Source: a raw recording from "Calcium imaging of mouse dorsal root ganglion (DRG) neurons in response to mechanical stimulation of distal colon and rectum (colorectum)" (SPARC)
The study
The authors keep ganglia connected to the colorectum ex vivo, stimulate the colorectum mechanically (distension, mucosal shear) and then chemically (acidic hypertonic solution, inflammatory soup), and image sensory neurons to characterise the chemosensitivity of colorectal afferents and locate them across ganglia.

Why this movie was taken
It is one of many recordings across mice, ganglia and stimuli, not chosen for what it shows. It films the S1 DRG of a female mouse, 14.8 weeks, saline group; the file name indicates mucosal shear (fluid flow along the colorectal lining). VGLUT2 sensory neurons express GCaMP6f (brighter when calcium rises); only a small share of a ganglion's neurons serve the colon. Widefield. Top: fluorescence, reduced in size. Bottom: same field, aligned, showing each spot's rise over baseline relative to its surroundings (black none, white 4%), lightly smoothed; it hides field-wide changes, and focus shifts, movement or debris can light it up. Rings or crescents when tissue shifts are probably dust. 175 frames, one kept in 12, over about 35 s (timed from this mouse's other recordings); brief events can be missed. Stimulus onset and scale not recorded.

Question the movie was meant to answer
Do any neurons in this ganglion change their calcium signal during mucosal shear, and if so which and when?

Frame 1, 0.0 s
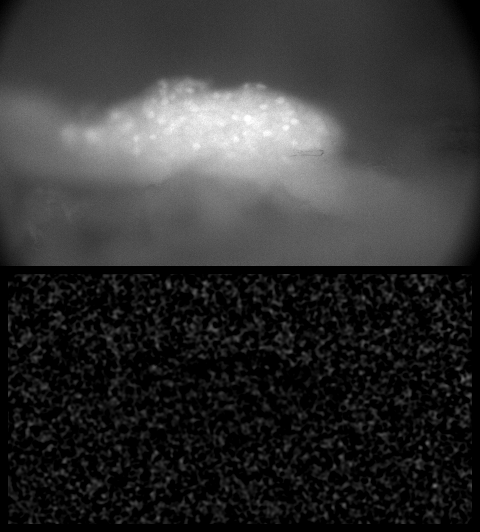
The S1 dorsal root ganglion holds the cell bodies of sensory neurons whose peripheral axons run, in a minority of cells, to the colorectum, and whose central axons enter the sacral cord. When fluid shears the mucosa, mechanosensitive endings there should depolarise and fire. Each spike that travels up the axon and invades the soma opens voltage-gated calcium channels, and GCaMP6f in VGLUT2 neurons reports the calcium entry. In other work, single spikes add small steps and trains sum into a rise that decays over a second or more as pumps and buffers clear calcium. The experiment asks which somata, if any, do this during shear.

For now the neurons appear to be at rest. Dozens of round somata stand out across the ganglion and along its upper edge, over a haze from deeper, out-of-focus cells, while the attached nerve or root tissue on either side is dim. The brightest somata need not be active: resting brightness also depends on indicator expression, depth and focus. The rise map supports quiet, with only fine grain inside and outside the ganglion and no patch the size of a soma. One frame cannot exclude steady firing already included in the baseline.

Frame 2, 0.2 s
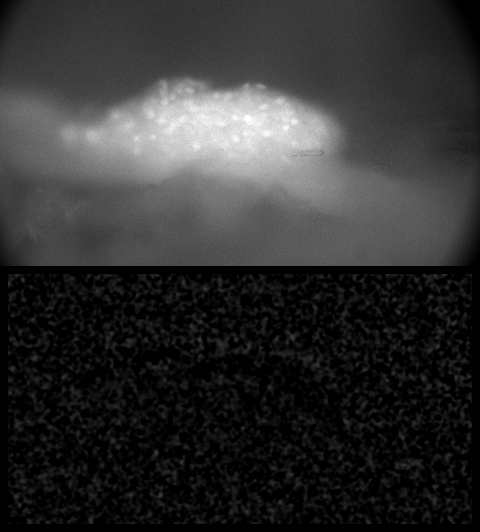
The ganglion's neurons stay quiet over this fifth of a second. The same somata keep the same relative brightness, and the rise map holds only fine grain, somewhat fainter than before and no stronger over the ganglion than over the tissue beside it. A soma invaded by a burst of spikes should show as a compact, cell-sized patch, because GCaMP6f brightens within tens of milliseconds and fades over several hundred, and none has appeared. The faintest smudge lies in the tissue below and beyond the ganglion, where no somata are resolved, so it is not a neuronal response.

This silence has two readings that the frames cannot separate: the shear flow may not have begun, or it may be running without recruiting any colorectal afferent in this focal plane. Isolated spikes in deep, blurred cells could also be lost in the haze.

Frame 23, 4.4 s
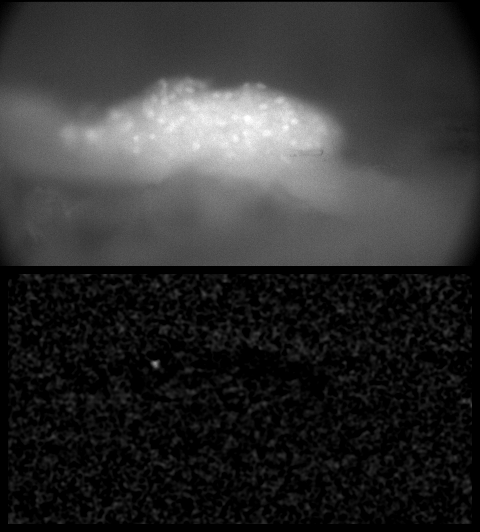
The ganglion has begun to move, and no neuron can yet be said to have fired. Its tissue sits almost perfectly still until 3.2 s, then shifts at 3.4 s by a few hundredths of a soma width and keeps jittering to 4.4 s. The colorectum and ganglion are joined by nerve, so a stimulus starting in the gut could tug the ganglion at this moment. That would make the movement a hint of flow onset, but nothing in the frames marks the flow itself.

A compact patch at the shoulder of the ganglion, near its upper edge, is the first candidate for a firing cell. It is faint from about 1.6 s, clearer at 2.4 s, weaker and displaced by about a soma width at 3.8 s, then brightest at 4.4 s back near its first position. A burst of spikes could brighten a soma this fast. However, the site dips below its baseline just before it brightens, it jumps, and the change follows the first tissue shift. Bright surface somata with sharp edges lie here, so small movement is the better reading.

The rest of the visible population remains quiet.

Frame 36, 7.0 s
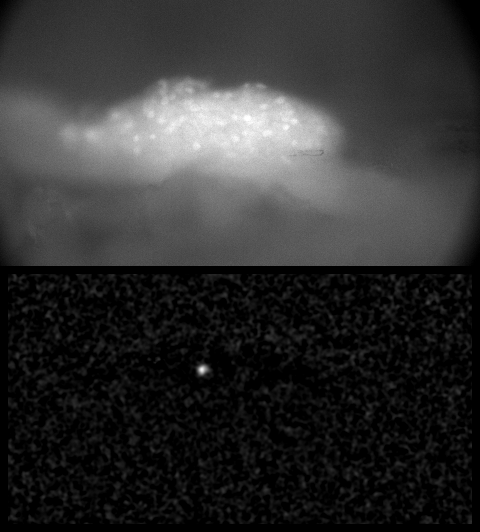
A neuron deeper in the ganglion body, several soma widths from the shoulder, has probably gone into sustained firing; call it the second neuron, after the doubtful first candidate. Its rise is just detectable at 4.6 s, clear by 5.2 s, nearly full by 6.4 s and still strong at 7.0 s, at about 4 to 5% over its neighbourhood. GCaMP6f would fade within about a second after a single burst, so this climb and hold suggests a continuing spike train, with calcium entry coming into balance with clearance. Its round, fixed shape, and a smooth climb while the tissue jitters back and forth, argue against movement. The cell is barely brighter than its surroundings at rest, so it is probably deep or weakly labelled.

The shoulder patch behaves differently: it flickers, peaks at 5.2 s, shifts slightly and is gone by 7.0 s, so it follows tissue movement better than firing.

The other somata remain quiet. The rise starts a little over a second after the ganglion began to move. If that movement came from the flow, such selective, maintained activity would suit a slowly adapting shear afferent, but ongoing spontaneous firing remains possible.

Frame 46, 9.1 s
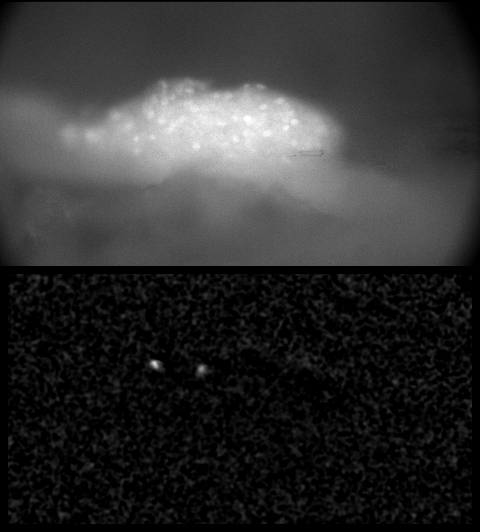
The second neuron, in the ganglion body, has probably slowed its firing without stopping. Its rise stays strong to 7.6 s, falls through 8.0 s to 8.4 s, then holds at a dimmer level to 9.1 s. If firing had ceased, GCaMP6f should have kept fading, so a lower plateau suggests a slower spike train with less calcium entry to balance clearance. That would fit a slowly adapting afferent, but also irregular spontaneous firing.

The shoulder site still looks like movement. It appears at 7.4 s, nearly vanishes by 7.6 s, shows at its displaced position at 7.8 s, and is strong at the first position from 8.2 s. Losing that signal within about 0.2 s is fast for calcium clearance in a soma, the patch is oblique, and the ganglion is jittering all the while. Real bursts could lie beneath it but cannot be read. A faint haze along the far upper edge at 8.4 to 8.6 s also suggests movement. The second neuron's level does not follow the jitter, so its dimming is more likely calcium than tissue shift.

No other soma clearly joins in.

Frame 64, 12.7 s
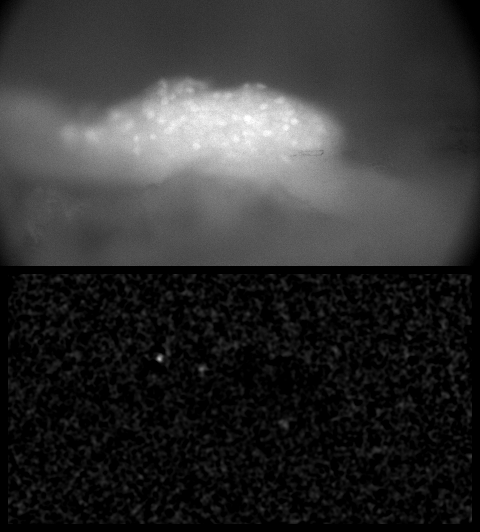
The second neuron, in the ganglion body, probably kept firing for most of this interval. Its rise persists in a fixed, round patch from 9.1 to 11.5 s and strengthens at 12.1 s, so calcium entry was still being renewed about seven seconds after it began. The late strengthening weakens my earlier idea of a simple slowly adapting decline; irregular or bursting discharge fits better. By 12.7 s the rise is much weaker. GCaMP6f could fade this far in 0.6 s if firing paused, but a focus shift could contribute, since a faint new smudge appears beside the dark debris at the ganglion's lower margin.

The first site, in the shoulder, now looks mainly like movement: its signal is gone at 9.7 s, returns as a faint spot or crescent, disappears at 11.5 s, and reappears by 12.7 s displaced from its 9.1 s position. A firing soma should stay put.

No additional neuron is convincingly recruited, and whether shear drives the second cell remains open.

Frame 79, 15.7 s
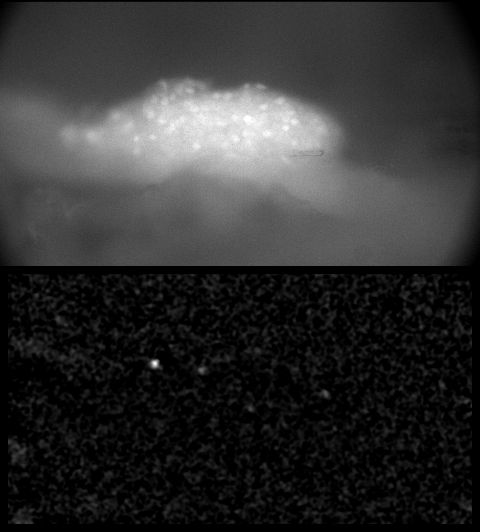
The second neuron, in the ganglion body, probably resumed firing and kept going. Its round patch holds its position throughout: it sinks to its lowest at 12.9 to 13.1 s, recovers by 13.7 s, is slightly lower at 14.1 s, stronger again at 14.7 to 15.3 s, then dimmer at 15.7 s. Even at the low point the cell stays about 1% above its starting level, so the calcium never clears completely. Calcium entry is probably being renewed by repeated bursts or an uneven spike train, now some ten seconds after it began. The smaller ups and downs may be noise or focus.

The first site, in the shoulder, reaches its strongest level of this interval at 15.7 s, but I would not call it firing. It fades by 14.1 s, returns, becomes a crescent over a dark patch at 15.3 s, then reappears in a displaced position. That wandering suits dust or moving tissue. Haze along the attached tissue and two faint spots in the ganglion accompany the latest brightening, so recruitment of new neurons is not convincing.

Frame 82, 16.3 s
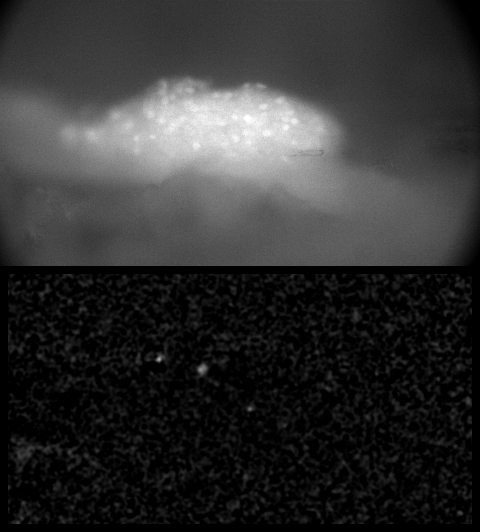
The second neuron, in the ganglion body, is probably still firing, with calcium entry outpacing clearance again. Its round patch is dim at 15.7 and 15.9 s, then brighter at 16.1 and 16.3 s without leaving its place. A renewed burst would explain this, but the tissue is moving as well, so part of the dip and recovery may be focus.

A third cell, deeper toward the lower middle of the ganglion, is now a tentative candidate: one of the two faint spots I dismissed at 15.7 s stays fixed through 16.3 s. It is small and weak, so a few spikes or a slight focus change would each fit. The other spot, near the far end of the ganglion, is gone by 16.1 s and gives no support for recruitment.

The shoulder signal stretches, shifts and ends beside a dark patch within 0.6 s, which strengthens the movement reading. The other somata show no clear rise.

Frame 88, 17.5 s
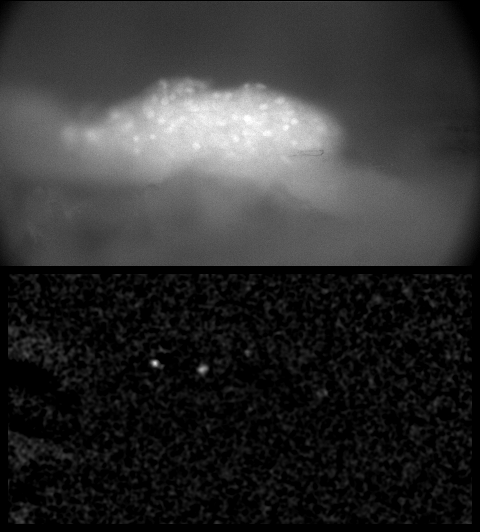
The second neuron, in the ganglion body, is probably still firing steadily, with calcium entry and clearance now close to balance. Its round patch keeps its place and nearly the same strength from 16.3 to 17.5 s, longer than GCaMP6f should hold after one burst. The attached tissue at one end of the ganglion lights up at 16.5 to 16.7 s, settles, then shows haze around a dark band by 17.5 s, as moving or refocusing tissue would. Because the second neuron barely changes through this, its rise is hard to explain by such movement, though a slow focus drift is not excluded.

The third candidate is withdrawn: its spot fades and is gone by 16.7 s, so a few spikes or focus remain equally likely. A faint spot near the ganglion's far end comes and goes at noise level. The shoulder signal still jumps in position and strength within 0.2 s, consistent with movement. No further neuron is clearly recruited.

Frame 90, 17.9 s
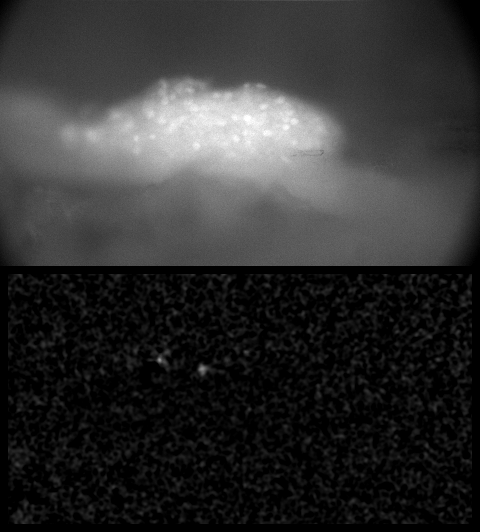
The second neuron, in the ganglion body, probably keeps firing, with calcium entry still roughly matching clearance. Its patch stays in place and dims only slightly from 17.5 to 17.9 s, within its usual flicker, so a slower spike rate need not be invoked. Meanwhile the haze and dark band in the attached tissue shrink by 17.7 s and are almost gone by 17.9 s, as tissue settling back toward its earlier position or focus would do. The cell's rise therefore survives both the disturbance and its reversal, which strengthens the case for real calcium entry, though not for shear as its cause.

The shoulder signal instead follows the settling: it weakens, shifts and breaks into thin streaks beside a dark patch within 0.4 s, more like displaced tissue or dust than calcium clearing from one soma. The faint spot near the ganglion's far end lasts to 17.7 s and then disappears, so it too may be focus or movement. No new neuron is convincingly recruited.

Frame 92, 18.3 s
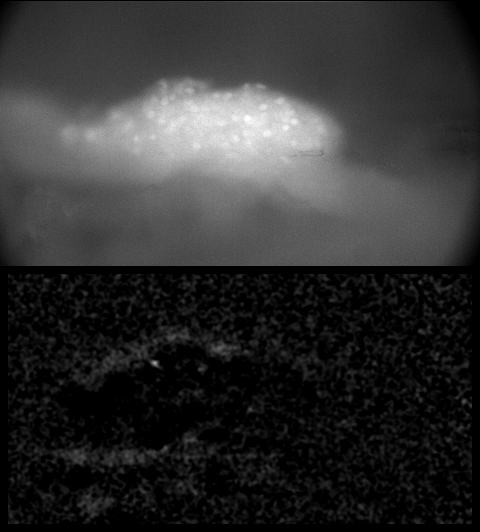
The second neuron's calcium is probably falling as its firing slows or pauses, while the ganglion slips briefly out of focus. Relative to nearby tissue its rise drops from about 3% at 17.9 s to about 2% at 18.1 s, before the main blur, and is still near 2% at 18.3 s. This steady decline is slow enough to be pumps and buffers clearing calcium from a soma.

The defocus is real and sharp. At 18.3 s the ganglion's interior falls dark in the rise map while haze grows along both its upper and lower margins, and many somata lose sharpness in the raw fluorescence. Light spreading outward from cells and deeper tissue would do this; a broad drop in neuronal calcium would not by itself brighten the margins. The neuron's patch almost disappears from the map in this frame, but part of that sudden loss comes from the blurred tissue around it, not from the cell.

The shoulder spot shifts again, and no new neuron is convincingly recruited. A mechanical pull from the colorectal flow is possible, but the frames cannot show its source.

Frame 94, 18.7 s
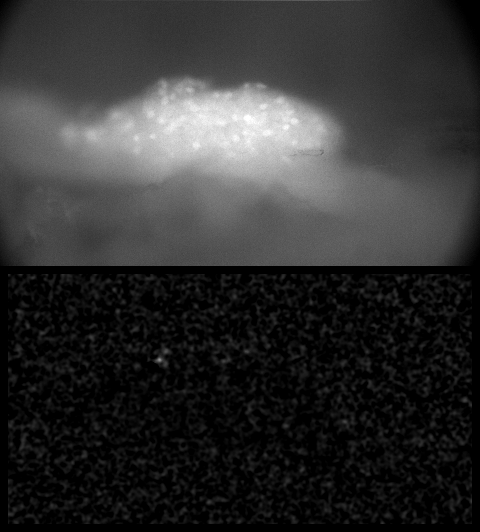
The second neuron, in the ganglion body, has probably paused or greatly slowed its firing. The haze along the ganglion's margins and the dark interior fade by 18.5 s and are gone by 18.7 s, as they would if the tissue settled back toward its earlier focus. Yet no soma-sized patch stands above the grain at this cell's place. Compared with nearby tissue, its rise shrinks further, from about 2% at 18.3 s to about 1% by 18.7 s, its lowest since it first built up. From 17.9 s the fall has been gradual over about 0.8 s, as expected if calcium entry dropped and the soma cleared what was there; in mouse DRG, the slower GCaMP6s decays after a spike with a time constant near 0.7 s (PMC5898788). It has not quite reached its starting level, so some entry or slow clearance remains possible. A slightly different focal depth could contribute.

The shoulder signal brightens at 18.5 s, then weakens and breaks into displaced specks, again like movement. No other neuron appears recruited.

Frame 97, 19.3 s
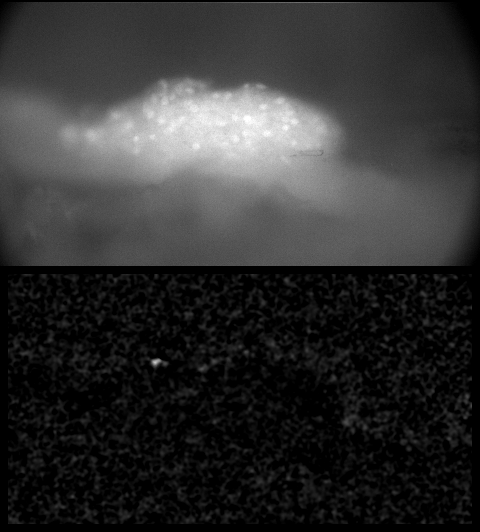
The second neuron, in the ganglion body, is probably firing again at a low rate. A faint rise returns at exactly its earlier place by 19.1 s and is a little clearer at 19.3 s, when the cell stands nearly 2% above its starting level relative to nearby tissue, up from about 1% at 18.7 s. A few spikes would be enough for this, so the pause seems to have been brief or incomplete. However, the ganglion moves again: from 18.9 to 19.1 s its far half darkens in the rise map while haze grows along the upper margin and around the far end, then partly recedes by 19.3 s. The increase is small enough that focus could contribute.

The shoulder signal brightens and branches at 18.9 s, then flattens and shifts slightly by 19.3 s, which still looks more like movement than calcium filling one soma. Another faint spot just inside the upper edge at 19.1 to 19.3 s appears with the haze, so I would not call it recruitment.

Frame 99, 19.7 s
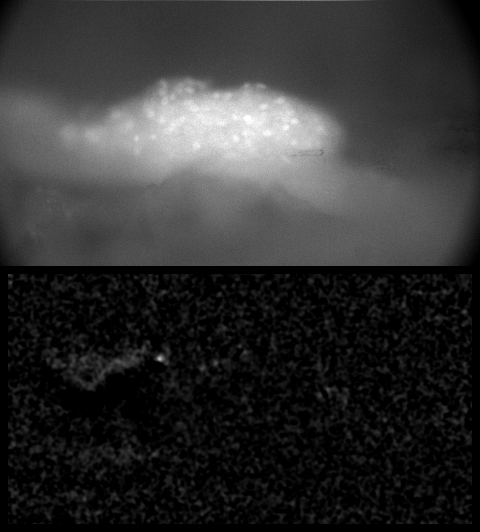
The ganglion is probably tilting or being tugged unevenly while the second neuron keeps up weak activity. The haze and dark zone at its far end largely clear by 19.5 s, while a broader haze over a dark band builds along the opposite, tapered end and sharpens by 19.7 s. Somata there blur in the raw fluorescence, as local defocus or displacement would cause; firing cells should instead give separate round rises.

The second neuron, in the ganglion body, lies in a fairly undisturbed part. A faint spot persists at its place at 19.5 and 19.7 s, still about 1.5% above its starting level relative to nearby tissue and well below its earlier strength. GCaMP6f should fade within about a second without spikes, so occasional firing probably continues, although a changed focal depth could add to so small a signal.

The shoulder signal again shifts with the tissue. A second faint spot appears close beside the second neuron, toward the upper edge, but it is near grain level, so recruitment is not established.

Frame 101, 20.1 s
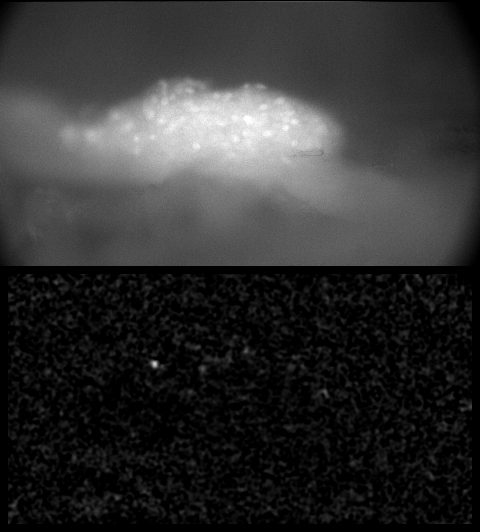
The second neuron, in the ganglion body, probably stays weakly active as the ganglion settles back after the tug on its tapered end. A faint spot holds its place at 19.9 and 20.1 s, about 2% above its starting level relative to nearby tissue, and survives into the calmer frame. That is roughly half its level near 17 s, so a low or intermittent spike rate is likelier than silence, with a lasting focus change as the rival.

Around the tapered end the haze thins by 19.9 s while the dark zone spreads into neighbouring ganglion, and both are almost gone by 20.1 s, when nearby somata look rounder in the raw fluorescence. A broad disturbance that reverses within 0.4 s fits tissue returning to position or focus better than many cells clearing calcium together.

The shoulder signal collapses to a streak, then reappears round and bright but displaced by about its own width. Its compact shape alone would suit a firing soma, but the jump does not. Another faint spot in the upper ganglion barely exceeds the grain.

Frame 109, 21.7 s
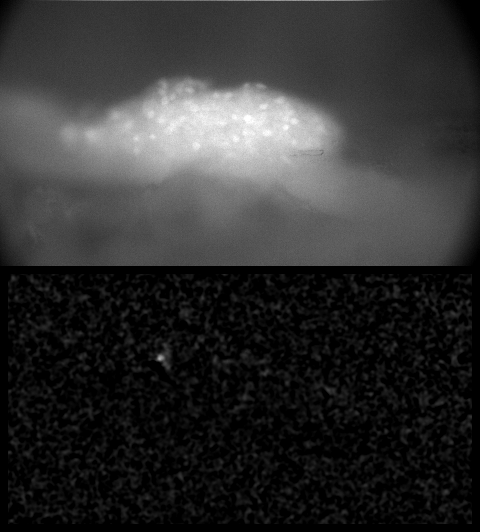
The second neuron, in the ganglion body, probably fires a little more and then quiets through this calmer stretch. Its faint rise dips at 20.3 to 20.5 s, is renewed at 20.7 to 20.9 s in exactly the same place at about 2% over nearby tissue, then fades into the grain by 21.5 to 21.7 s, ending near 1%. A few spikes followed by clearance would give this small step and decay; with no broad haze in the interval, a large focus change is less likely to explain it.

The shoulder signal shrinks almost to nothing at 20.9 s, is round and bright at 21.1 s where it stood at 20.1 s, then spreads and ends displaced beside a dark patch. This switching between two positions within a few tenths of a second suits small back-and-forth tissue motion, not calcium in one soma.

The other faint spots in the upper ganglion last to 20.9 s, then change shape and sink toward the grain, so they give no firm evidence of recruitment.

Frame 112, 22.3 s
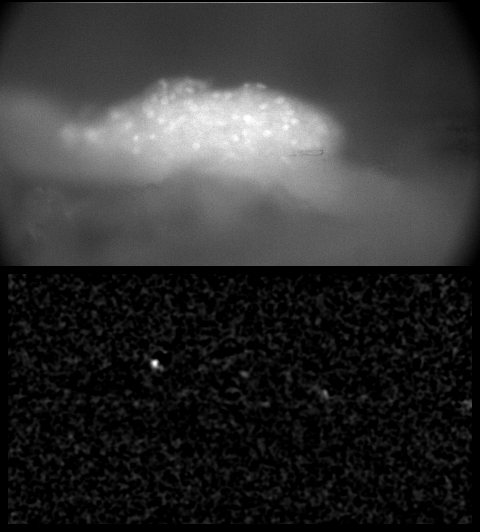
The ganglion has probably shifted again slightly, and no neuron shows a secure new calcium rise. The shoulder signal shrinks to a thin streak at 21.9 s, then is round and bright at 22.1 to 22.3 s, displaced and beside a dark patch. A firing burst could brighten a soma this quickly, but it would not move the soma or leave a dark neighbour, so tissue motion remains the better reading.

Two faint spots appear with that jump, one in the middle of the ganglion and one near its far end, both still present at 22.3 s. A few spikes in each cell could do this, but a similar spot lights up outside the ganglion, where no somata are resolved, so movement is at least as likely. The far-end area has flickered before without lasting. The middle spot is about four soma widths from the second neuron, so it is a separate site.

The second neuron shows no patch above the grain, though it still sits about 1% above its starting level relative to nearby tissue, so it is probably nearly silent.

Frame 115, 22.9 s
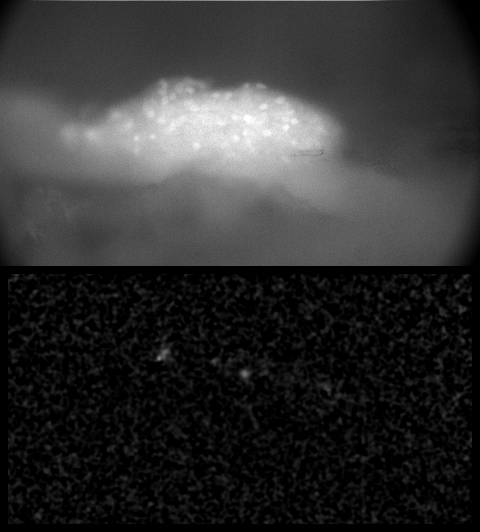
A neuron in the middle of the ganglion has probably begun firing, with calcium entry outpacing clearance. The faint spot seen there at 22.3 s holds its place and becomes rounder and stronger through 22.7 and 22.9 s. Repeated spikes could build calcium this way, whereas GCaMP6f should be fading by now after one brief burst. The spot lies over no conspicuously bright soma, so the cell may be deep or weakly labelled.

Its companions do not follow: the far-end spot breaks into diffuse haze by 22.5 s, and the one outside the ganglion fades by 22.7 s. Movement is therefore a less likely explanation for the middle spot than I judged at 22.3 s, although slow focus drift could still contribute. This is a different cell from the second neuron, which lies about four soma widths away and shows only a weak residual signal at 22.9 s.

The shoulder signal breaks up, then returns displaced, still like tissue motion. The new rise comes late, long after the ganglion first moved and the second neuron first brightened, so if both are shear afferents they were recruited at different times; without a stimulus mark that stays open.

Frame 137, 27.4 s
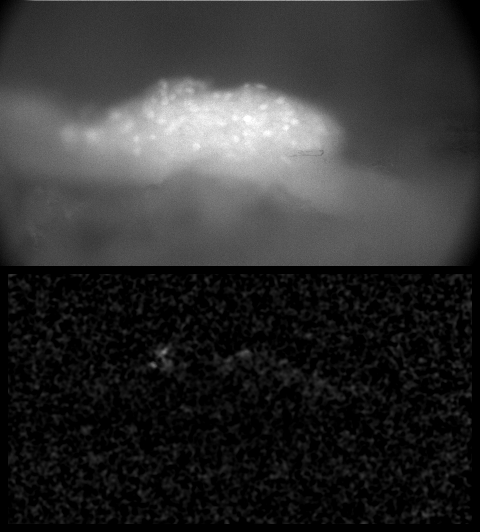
The second neuron, in the ganglion body, has probably resumed strong firing and then stopped. At exactly its earlier place a rise reappears at 23.3 s, is clear by 23.5 s and stays strong to 24.9 s at 3 to 4% over nearby tissue, close to its level near 17 s. It then falls from 25.1 s and is gone by about 25.9 s. A spike train lasting a second or more, followed by pumps and buffers clearing the calcium, would produce this plateau and decay, and the patch stays put while the shoulder signal jumps.

The middle neuron's rise peaks at 23.1 to 23.3 s, at about 2%, and fades through 24.3 s, so its firing probably stopped as the second neuron's restarted. Shared drive or coincidence could explain the brief overlap.

The ganglion's jitter stops at about 25.7 s, within a second of the second neuron's decline, leaving the tissue in a slightly different resting position. If the flow was causing the jitter, the cell quietened as the flow ended; focus is the rival, but the decline starts just before the tissue settles. Afterward haze along the upper ganglion strengthens toward 27.4 s and the shoulder becomes a ring of specks, like displaced dust or tissue. No new neuron is convincingly recruited.

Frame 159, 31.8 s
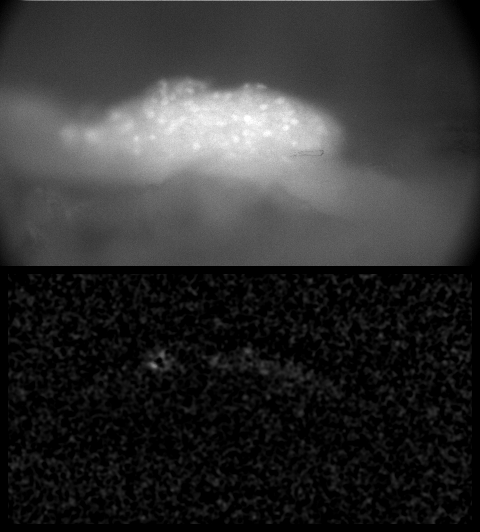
The ganglion has probably come to rest in a slightly changed position or focus, and no neuron shows a convincing new calcium rise. The jitter of earlier seconds is absent throughout. The haze along its upper part persists from 27.4 to 31.8 s, waxing and waning a little but never resolving into round, soma-sized rises. A weak calcium rise shared by many cells could look like this after blurring. However, the band follows the upper slope, and at the shoulder the signal stays a ring of specks around a dark centre, as displaced dust or tissue would, so a lasting shift is more likely. Unlike the earlier tugs, which reversed within a second, this one is maintained.

The second neuron and the middle neuron show no renewed rise and sit close to their starting levels, so they are probably silent or nearly so. The small patch within the haze at 27.4 s only flickers with its surroundings and gives no evidence of recruitment. Weak firing beneath the haze could still be missed.

